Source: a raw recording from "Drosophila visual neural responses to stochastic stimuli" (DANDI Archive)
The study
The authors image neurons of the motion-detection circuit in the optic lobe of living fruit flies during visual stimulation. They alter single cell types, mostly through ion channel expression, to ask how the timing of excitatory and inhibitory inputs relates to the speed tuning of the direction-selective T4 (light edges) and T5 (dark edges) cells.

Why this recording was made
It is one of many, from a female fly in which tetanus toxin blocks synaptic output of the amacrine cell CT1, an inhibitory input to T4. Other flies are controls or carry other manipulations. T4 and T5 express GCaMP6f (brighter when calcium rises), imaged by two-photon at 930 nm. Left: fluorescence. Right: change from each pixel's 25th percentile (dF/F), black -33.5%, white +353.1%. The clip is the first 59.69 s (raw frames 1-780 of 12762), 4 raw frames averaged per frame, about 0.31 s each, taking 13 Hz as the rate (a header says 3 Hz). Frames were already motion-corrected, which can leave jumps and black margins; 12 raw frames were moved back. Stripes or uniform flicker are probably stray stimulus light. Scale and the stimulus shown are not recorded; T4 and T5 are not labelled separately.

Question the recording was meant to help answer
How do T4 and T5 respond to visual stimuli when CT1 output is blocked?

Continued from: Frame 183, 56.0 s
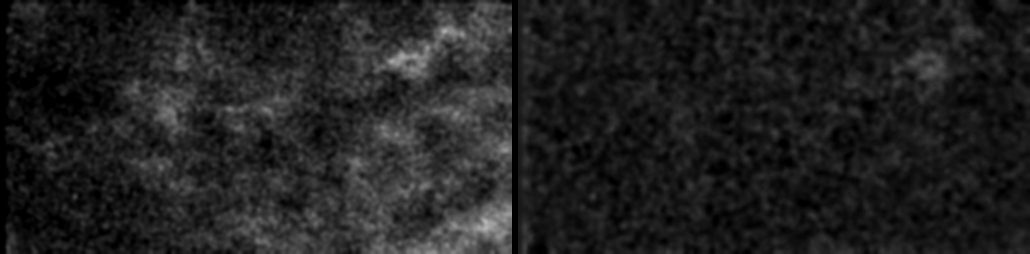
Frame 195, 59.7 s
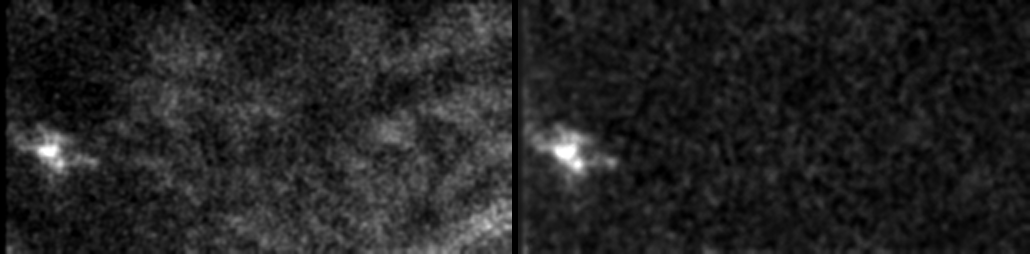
A compact group of T4/T5 processes at the neuropil edge opposite the long-lasting site switched on strongly, ending a quiet spell in the population. From 57.8 to 59.1 s the dF/F map held no clear patch. By 59.7 s GCaMP6f in a lobed core, probably axon terminals, was near the top of the dF/F range, with a short beaded side branch. Resting bands elsewhere barely changed, so rapid local calcium entry within about 0.6 s fits better than drift. Faint signals near this edge at 56.6-57.2 s were too weak to call a response.

The pattern closely repeats the one that opened the first sweep at 11.1 s, 48.6 s earlier and after two sweeps each way. The stimulus cycle is therefore probably starting again, although the clip ends before a sweep can follow. The same processes responding at the same phase argues against spontaneous activity.

The oblique site lost its signal between 57.2 and 57.8 s with little change in surrounding texture, so its input probably stopped rather than the focus shifting. With CT1 output blocked, responses stay local and recur reliably; altered tuning still needs matched controls and the stimulus record.

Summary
T4 and T5 neurons report the direction of moving light and dark edges. From other work, they combine offset excitatory and inhibitory inputs, including CT1 inhibition (PMC6338461), and send axons to direction-specific lobula plate layers (PMC5582866). Here CT1 output is blocked, and GCaMP6f reports calcium in T4/T5 processes.

After a slow local rise at 0.3-9 s, four ordered sweeps crossed the tissue. Those at 11.1-14 s and 23.4-26 s ran one way; those at 33-36.3 s and 45.5-48.5 s ran the opposite way. A patch stayed active, with a second rise, from 26 to about 31 s, and another at 49.8-57.2 s. At 59.7 s the site that opened the first sweep fired again, 48.6 s later. Other flies of the set, controls included, show activity at the same recording times, with the same reversal in the clearest ones. The sweeps are thus almost certainly driven by moving edges. Background light in the dimmest tissue rose after the first and third sweeps and fell after the second and fourth, so these edges were probably light, dark, light, dark.

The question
Partly. With CT1 output blocked, T4/T5 processes still give strong, local calcium rises that travel in retinotopic order, both ways (examples at 12.3, 24.9, 34.2 and 46.5 s). The two directions favour neighbouring strips, which suggests that some direction selectivity survives, assuming the toxin worked. Sweep responses lasted about 0.3-0.6 s at half height, no longer than in three control flies (about 0.6-1.2 s), though imaging planes were not matched.

The movie does not show whether CT1 block changed response size, speed tuning or degree of selectivity. It has no stimulus record or matched controls, and does not mark T4, T5 or layers. Its dF/F is relative to each pixel's own low values, so steadily raised calcium would be missed.

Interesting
1. The first sweep ran along an outer curved strip, reused in part by the second; the third ran along an inner strip, reused in part by the fourth. Adjacent lobula plate layers for opposite directions would look like this, and in two controls opposite sweeps also lit different tissue. The separation is fairly secure, the anatomy a guess. Layer markers and edges in four directions would test it.

2. The upper tissue was nearly silent in the first sweep but strongly and similarly active in the second and fourth, whatever their direction. If those were dark edges, it may hold T5 dendrites or other T5-driven processes. Confidence is moderate. T4- or T5-specific GCaMP would decide. A thin neurite toward the lower edge was also active in both (24.9 and 46.5 s).

3. Activity persisted for seconds in one upper region after both probable dark edges (26-31 and 49.8-57.2 s) but not after the light ones. Sustained input in darkness is likely; focus drift is less so, since surrounding texture held. Whether CT1 block causes it needs repeats and control flies at matched positions.

